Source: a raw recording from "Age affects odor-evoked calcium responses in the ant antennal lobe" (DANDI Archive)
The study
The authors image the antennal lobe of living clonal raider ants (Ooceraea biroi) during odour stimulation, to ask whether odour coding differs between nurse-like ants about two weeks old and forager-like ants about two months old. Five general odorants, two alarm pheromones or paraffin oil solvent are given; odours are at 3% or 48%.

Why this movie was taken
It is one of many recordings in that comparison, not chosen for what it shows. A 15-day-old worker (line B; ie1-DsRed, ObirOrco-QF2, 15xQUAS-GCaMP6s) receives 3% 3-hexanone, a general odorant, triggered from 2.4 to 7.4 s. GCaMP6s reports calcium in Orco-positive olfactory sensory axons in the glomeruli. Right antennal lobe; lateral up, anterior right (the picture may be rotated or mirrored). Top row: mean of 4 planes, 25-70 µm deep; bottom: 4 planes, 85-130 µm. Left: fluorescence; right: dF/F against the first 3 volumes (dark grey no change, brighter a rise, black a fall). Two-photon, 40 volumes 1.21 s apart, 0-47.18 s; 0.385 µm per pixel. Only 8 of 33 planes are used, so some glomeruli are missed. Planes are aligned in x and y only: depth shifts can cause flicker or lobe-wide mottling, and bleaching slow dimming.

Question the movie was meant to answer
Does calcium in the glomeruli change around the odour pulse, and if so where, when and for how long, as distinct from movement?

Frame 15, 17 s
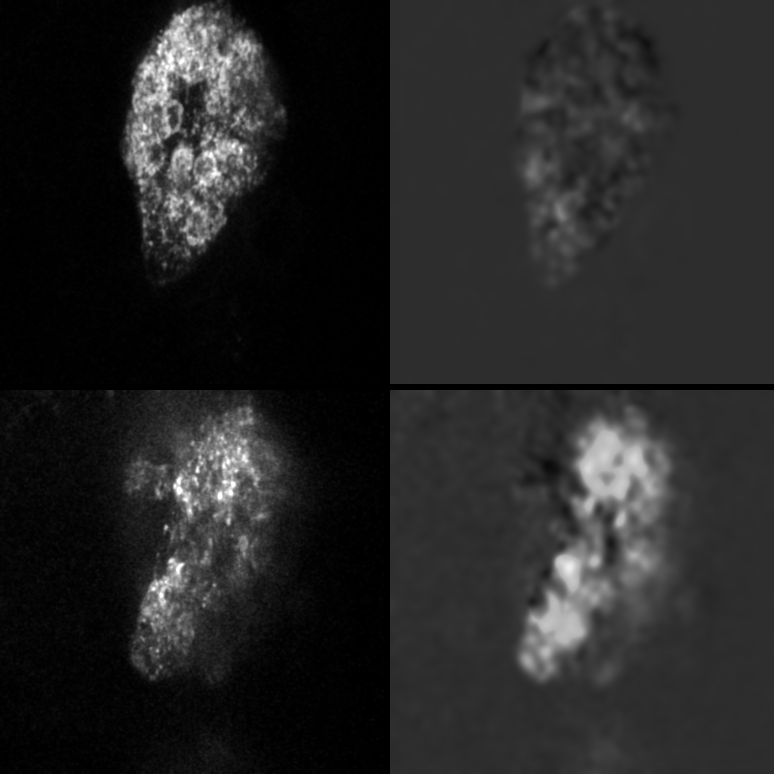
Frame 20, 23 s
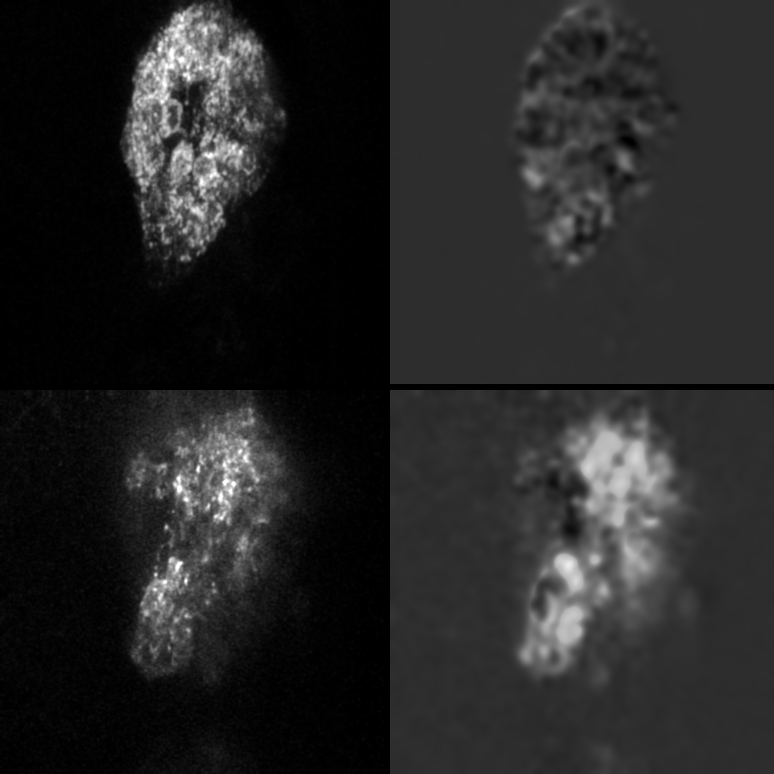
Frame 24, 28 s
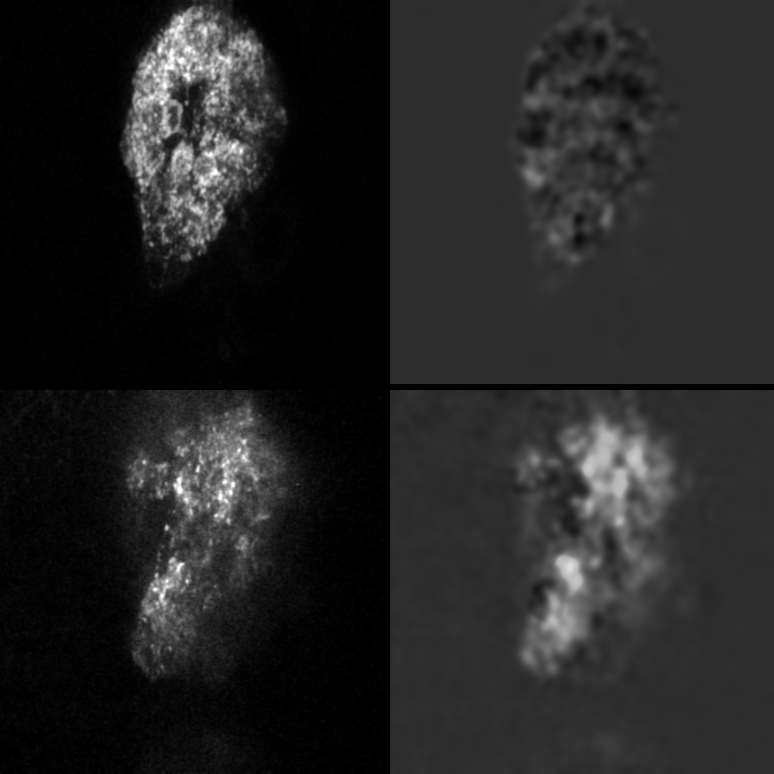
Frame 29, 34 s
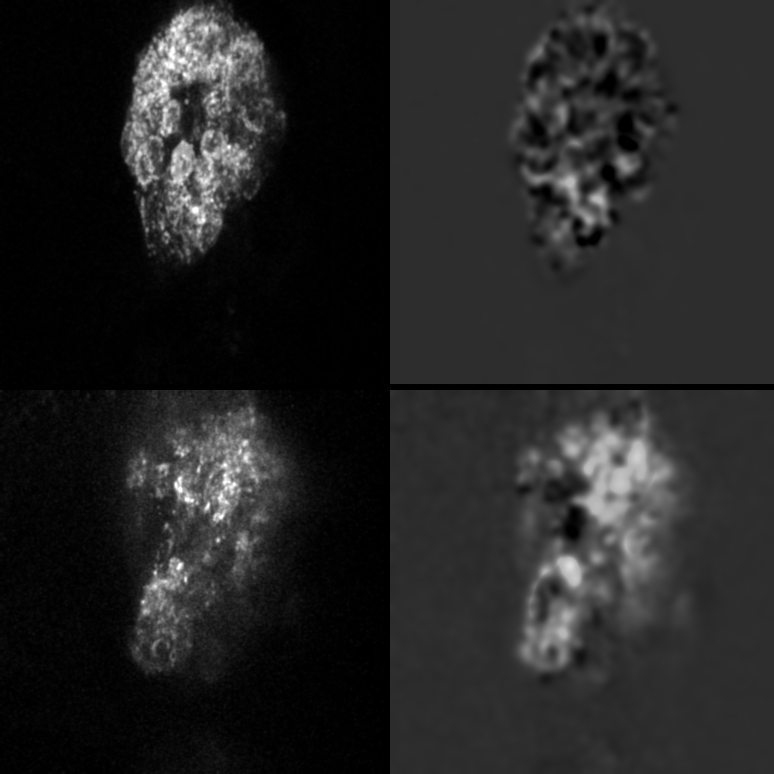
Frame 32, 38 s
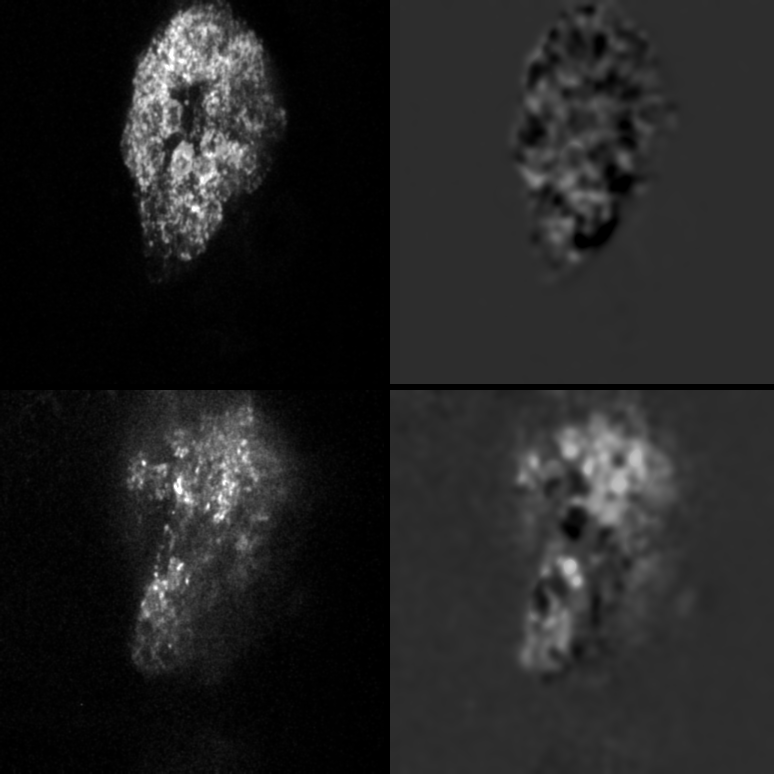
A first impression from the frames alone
Calcium signal in the lateral deep terminals outlasts a 5 s ketone pulse by about 40 s. The frames show the lateral group fused and bright by 13 s and still clearly raised at 47 s, at roughly half its peak by the notes, with a slow, stepwise decline. It stays raised when the shallow anatomy matches rest (about 15 s), and it reads far above its 2-4 s level when the lobe is again near that position (after 35 s). Displacement therefore explains only part of it. GCaMP6s off-kinetics are normally much faster than this. The mechanism is inferred: prolonged receptor-neuron firing, ketone retained in the sensilla or on the antenna, slow odour clearance, or weakened presynaptic inhibition. The notes report that two other ants given the same pulse recovered sooner, which suggests a difference in this animal or its preparation.

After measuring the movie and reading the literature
Smell-nerve calcium outlasts a short odour pulse
In one of three young ants, calcium in deep smell-nerve endings stayed raised for about 40 seconds after a 5-second puff of a ketone, in both trials examined, but the two other ants recovered within roughly ten to twenty seconds and the cause is unknown.

The cause of this signal is untested: no solvent trial, odour-detector trace or full 3D registration was available. What is seen is a late calcium rise in 2 of 4 3-hexanone movies, both from 1 of 3 ants.

In the main movie the deep lateral terminals brighten by about 60% at 10-15 s and are still 38-41% above the first volumes at 39-47 s. The medial group rises as much but half-decays at 29 s.

Movement made part of this. In frames 3-4, before the response, a shift alone raises the lateral group by 12-17%, and the lobe ends near that position. The late lateral image equals that displacement pattern plus 0.42 of the response pattern. Against matched frames the late excess is 21% (18-25%), and 17% against the brightest pre-odour value of each block; medial excess is near zero. Deep as well as shallow anatomy matches in these frames. Over the brightest blocks of the whole deep panel the median excess is only 1%: the late signal is local. Because each panel averages planes 15 um apart, a hidden shift cannot be fully excluded.

Controls agree. The same ant given ethanol shifts in depth without a rise. After bleaching correction the late lateral value is +0.37 here and +1.20 in this ant's other 3-hexanone trial, against -0.09 to +0.09 in ethanol, two other ants and an older ant. The other trial half-rises at 13.3 s, peaks at 24 s and keeps about half at the end, medial group included; its depth match is poor, so its size is approximate. The two other ants half-decay at 8.5-12 s raw, 10-16 s after linear correction and up to 22 s by another correction, and their deep planes may sample other glomeruli. The contrast is real but rests on three ants.

Late, slow rises fit odour reaching or leaving this antenna slowly. They also fit an intrinsic component: in fly receptor axons a 5 s odour evokes 40-90 s of calcium, with a delayed, store-dependent part under GABA control (PMC3226658). A failing preparation is the third option; no travelling wave was found.

The source paper reports broad 3-hexanone responses in young ants at 48%, not their duration in the passages read. What is left as new is one ant's instance of a kind known in flies. It also suggests a caution (inference): one animal's plateau could weigh on area-under-curve comparisons.

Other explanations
1. Depth shift as the whole account of the late lateral signal in the main movie: about 12%. For: about half of it, and nearly all of the late medial signal, is displacement; anatomy steps at 33 s. Against: matched-depth remainder in shallow and deep anatomy, +0.56 to +0.65 near rest, same-ant repeat, ethanol shifts with no rise.
2. Laser, gain or stray light: about 2%. For: tissue outside the lobe brightens around the pulse in all five young-ant movies, ethanol included, cause unknown. Against: it falls back close to baseline by roughly 20-25 s in the deep strip.
3. Rig-wide slow odour clearance or leaking valve: about 10%. Against: two other ants recover. The record lists one 3% day for two-week ants, so probably the same rig and day; retention at this one antenna stays open.
4. Spreading-depolarisation-like event in the same ant's other trial: about 5%. For: lobe-wide, slow, large. Against: half-rise quartiles 13.0-14.3 s, weak gradient (R2 0.24), no clear front at 1.2 s sampling.
5. GCaMP6s off-kinetics: about 2%. Against: same indicator recovers sooner in two ants.
6. Different deep glomeruli sampled in the other ants: not excluded. Their deep panels look more diffuse, so the between-ant contrast is not glomerulus-matched.

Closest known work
Nearest, PMC3226658 (opened, passages): fly receptor-neuron axon terminals, 5 s odour, first responses about 40-90 s, with a delayed, slow-rising component from intracellular calcium stores that depends on GABA-B receptors. Same: compartment, pulse length, duration, slow rise. Differs: fly, aequorin, other odours, adapts on repetition. Left as new: an instance in an ant, with GCaMP6s and a ketone, in one of three animals.
PMC5960692 (opened, passages): prolonged calcium in fly receptor axons after 10 s odours; positive responses in most glomeruli reach baseline within the 20 s recording; pulses checked by detector.
PMC4994068 (opened, passages): strong odour gives sustained post-pulse firing in fly receptor neurons, sharpened by presynaptic GABA receptors; seconds.
PMC6581506 (opened, passages): fly axon-terminal calcium sustained during long stimuli.
PMC2841603 (opened, passages): Camponotus projection neurons, return over several seconds after 1 s odours.
PMC11265976 (source, opened, passages): broad 3-hexanone responses in young ants.
PMC13733831 (opened, only 2,027 characters): developing ant olfactory system, no match.

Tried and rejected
Depth shift as the whole account: rejected by matched frames and pattern fit, though it removes about half of the late signal. Could the projection or averaging have made it? Partly: each panel averages 4 planes 15 um apart, so a depth shift swaps structures in and out; that made the displacement half. The remainder survives where both shallow and deep anatomy match, but a shift hidden between planes cannot be excluded. The 47 s excerpt ends before recovery, so total duration is unknown.
Bleaching: corrected; it lengthens the other ants' half-decays from 8.5-12 s to 10-16 s (linear), or 16-22 s when divided by the shallow lobe, so the between-ant contrast is smaller than raw traces suggest. My earlier idea that ethanol bleaching makes the main remainder an underestimate is dropped: the main movie's own shallow lobe barely declines.
Travelling wave: not found (R2 0.01 main, 0.24 other trial).
Lateral specificity: not general; in the same ant's other trial medial persists too.
Raised baseline at the next trial: untestable, order unknown and laser recalibrated (raw lateral baselines 389, 315, 284).

